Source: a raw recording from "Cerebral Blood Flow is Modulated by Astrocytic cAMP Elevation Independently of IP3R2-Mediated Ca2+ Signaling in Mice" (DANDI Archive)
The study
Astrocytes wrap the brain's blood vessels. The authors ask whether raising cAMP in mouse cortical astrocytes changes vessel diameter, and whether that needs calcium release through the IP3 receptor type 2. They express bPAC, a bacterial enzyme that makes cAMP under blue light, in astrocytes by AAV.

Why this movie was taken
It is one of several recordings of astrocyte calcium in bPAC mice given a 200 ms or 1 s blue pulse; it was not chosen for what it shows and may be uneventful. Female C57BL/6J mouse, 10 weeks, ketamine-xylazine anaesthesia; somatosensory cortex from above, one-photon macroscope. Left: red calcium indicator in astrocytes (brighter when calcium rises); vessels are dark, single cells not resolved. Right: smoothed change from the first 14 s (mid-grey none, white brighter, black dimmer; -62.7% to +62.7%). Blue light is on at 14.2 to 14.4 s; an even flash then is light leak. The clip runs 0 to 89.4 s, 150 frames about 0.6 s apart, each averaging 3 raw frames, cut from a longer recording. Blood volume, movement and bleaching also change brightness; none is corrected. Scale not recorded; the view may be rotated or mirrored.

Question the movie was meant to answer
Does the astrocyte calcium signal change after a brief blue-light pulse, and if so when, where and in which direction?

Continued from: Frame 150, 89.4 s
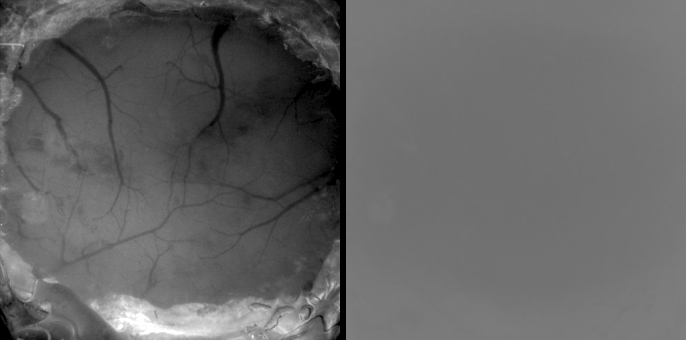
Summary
Cortical astrocytes tile the tissue and wrap its vessels. Here bPAC should let blue light raise their cAMP without a receptor, while a red indicator reports their pooled calcium. The astrocytes stayed quiet until the pulse at 14.2-14.4 s, as ketamine-xylazine would favour. Once the light leak had passed, their signal rose across the exposed cortex: over central cortex 16% above baseline at 15.0 s, 40% at 15.6 s, and a peak of about 54% at 16.8 s. No wave crossed the field, though weaker-responding margins ran a few tenths of a second behind. The cells were probably driven in parallel, with cAMP promoting calcium release or entry. Central decline was under way by 17.4 s and reached half-peak near 20 s, probably as pumps outpaced release. A low shoulder held about 10% from 26 to 32 s, then gave way to 4-5% at 42.0 s. From about 42 s a slow dimming below baseline began around the thick pial trunks and took in the rest by about 67 s, settling at 7-8% under baseline centrally. The pial vessels kept their calibre to within about 2%.

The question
Yes: the astrocyte calcium signal rises after the pulse, once and nearly everywhere in the exposed cortex. The rise is first readable at 15.0 s, grows at 15.6 s after the light is off, peaks at 16.8 s centrally (up to 17.4 s at the margins) and is about four-fifths gone by 26 s. It is strongest in the area with the brightest resting signal, where the true peak is clipped, and weaker in the round patch, the far margin and the non-cortical rim. The movie answers timing and direction of the rise clearly, and location only regionally. It leaves the late dip unresolved between calcium and blood volume; bleaching contributes, but the dip comes too fast and too regionally to be bleaching alone. The movie cannot prove that bPAC caused the rise. Other bPAC recordings in the set also rise after the light, but none is a bPAC-free control.

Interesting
1. The calcium rise halves within about 3 s of its peak, although bPAC usually makes cAMP for longer, and a weak shoulder lasts to about 32 s. The coupling may limit itself through IP3 receptor inactivation or store depletion, with lingering cAMP feeding the shoulder. I am confident of the time course, but not of the mechanism. Imaging cAMP and calcium together, giving paired pulses, and comparing IP3R2 knockouts and bPAC-free controls would test it.

2. The rise is nearly synchronous, within about a second of the pulse. Direct cAMP action in each cell is likely, but light reaching the eyes could instead trigger arousal and noradrenaline release. Blue light alone did not raise astrocyte endfoot calcium in mice lacking light-sensitive proteins (PMC5290324), and in another bPAC mouse given the same pulse the signal was still near baseline at 15.0 s and peaked near 18 s, which argues against the indicator simply brightening in blue light. I am moderately confident of parallel activation. Shielding the eyes, blocking adrenergic receptors, and faster cellular imaging would separate these.

3. The late dip starts around the thick pial trunks and reaches the opposite side some 10 s later. I am confident of this order, but not of its cause. Slow filling of small vessels would absorb light, and blue light can itself dilate arterioles (PMC5290324); a regional calcium undershoot would look the same. Imaging a calcium-insensitive red protein, or haemoglobin absorption, alongside the indicator would decide.

4. The round patch rises by about two-thirds as much as its surroundings, recovers at the same relative rate and later dips less. It may hold few expressing astrocytes, or have more signal from non-responding background. Histology for bPAC and indicator, plus two-photon imaging, would show which.

